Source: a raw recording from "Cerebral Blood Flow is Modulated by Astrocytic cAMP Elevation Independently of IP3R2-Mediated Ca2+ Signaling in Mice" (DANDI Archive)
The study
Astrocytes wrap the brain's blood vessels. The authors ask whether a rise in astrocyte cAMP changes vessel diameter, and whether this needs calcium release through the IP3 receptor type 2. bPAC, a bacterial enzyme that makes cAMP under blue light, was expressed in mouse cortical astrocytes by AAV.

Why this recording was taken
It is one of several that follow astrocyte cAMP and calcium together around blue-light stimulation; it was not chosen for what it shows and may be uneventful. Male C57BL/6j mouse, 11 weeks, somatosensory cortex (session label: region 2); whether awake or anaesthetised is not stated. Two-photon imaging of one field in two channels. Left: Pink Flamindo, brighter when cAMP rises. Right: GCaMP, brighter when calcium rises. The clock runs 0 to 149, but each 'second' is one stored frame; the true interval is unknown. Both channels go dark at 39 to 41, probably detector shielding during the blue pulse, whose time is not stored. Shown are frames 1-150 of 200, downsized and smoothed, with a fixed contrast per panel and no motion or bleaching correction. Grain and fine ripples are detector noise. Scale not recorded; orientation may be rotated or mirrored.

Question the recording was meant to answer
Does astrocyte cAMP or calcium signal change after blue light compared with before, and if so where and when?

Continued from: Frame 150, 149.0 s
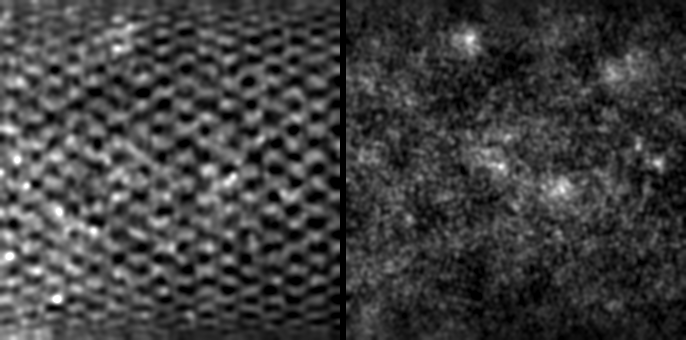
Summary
Cortical astrocytes carry cAMP, made by cyclases and cleared by phosphodiesterases, and calcium, released largely through IP3 receptors and returned by SERCA. bPAC should add cAMP under blue light. From 0 to 38 the astrocytes were at rest: GCaMP marked a few presumed cell bodies that flickered without spread, and Pink Flamindo was weak and diffuse. The light probably came at 39 to 40, when both sensors were blocked. When signal returned at 41, calcium was raised across the whole field, in cell bodies and in the processes between them. Average GCaMP peaked at 42 at about 1.9 times its pre-light level, fell to 1.25 times at 44 and was at baseline by 47. The cells had not moved sideways. Pink Flamindo rose by about a fifth with it, mostly as GCaMP bleed-through would predict, then stayed about 8 to 11% up to 49 and somewhat longer over the lower central cell. Afterwards cells flickered independently and both sensors drifted slightly down. Interference limited Pink Flamindo in bouts before the light and at 48 to 51, 64 to 68, 84 to 90, 109 to 117 and from 144.

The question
For calcium, yes: GCaMP rises in every part of the field by the time signal returns and recovers within about six frames. A second recording of the same mouse and field repeats it with a closely matching spatial pattern, and recordings from three other mice also show a strong rise after the gap, one of them delayed by several frames. That makes chance, movement or a shutter effect unlikely causes. For cAMP, no large lasting rise is visible: diffuse Pink Flamindo is within about 2% of its pre-light level in the clear stretches (71 to 80, 91 to 108, 120 to 136). A small early rise, to about 49 between cells and to about 58 in the lower central cell, is possible but uncertain. Whether bPAC causes the calcium rise is not shown, because every comparison recording also carried bPAC. In mice without light-sensitive proteins, blue light did not raise astrocyte endfoot calcium (PMC5290324). In unanaesthetised mice, however, startle raises astrocyte calcium without detectable cAMP (PMC6981284). Whether IP3R2 is needed was not tested.

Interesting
1. Calcium rose strongly while Pink Flamindo hardly changed for long. cAMP and PKA can sensitise IP3R2 (PMC5471599), so a small or local cAMP rise might suffice, or the visible light may have aroused the mouse through noradrenaline. I favour bPAC with low confidence. Littermates without bPAC, a shielded eye and noradrenaline blockers would decide.

2. The lower central cell kept Pink Flamindo roughly a fifth up until about 58, after its GCaMP had recovered, and a weaker excess follows the light in the same cell in the second recording. This could be cAMP outlasting calcium. Confidence is low, as other cells do not clearly share it. Repeated pulses and a cAMP-insensitive version of the sensor would test it.

3. The upper-right cell peaked at 41 to 42 and the lower-left patch at 42 to 43, while the upper cell gained only about a third. Cells may differ in bPAC level or calcium stores. The differences are fairly sure, their cause is not. Faster imaging with bPAC labelled would help.

4. Immobile Pink Flamindo puncta mostly lack GCaMP partners. At 11 weeks, sensor accumulated in lysosomes seems likelier to me than lipofuscin, with moderate confidence. Lysosomal staining and imaging of sensor-free tissue would separate them.

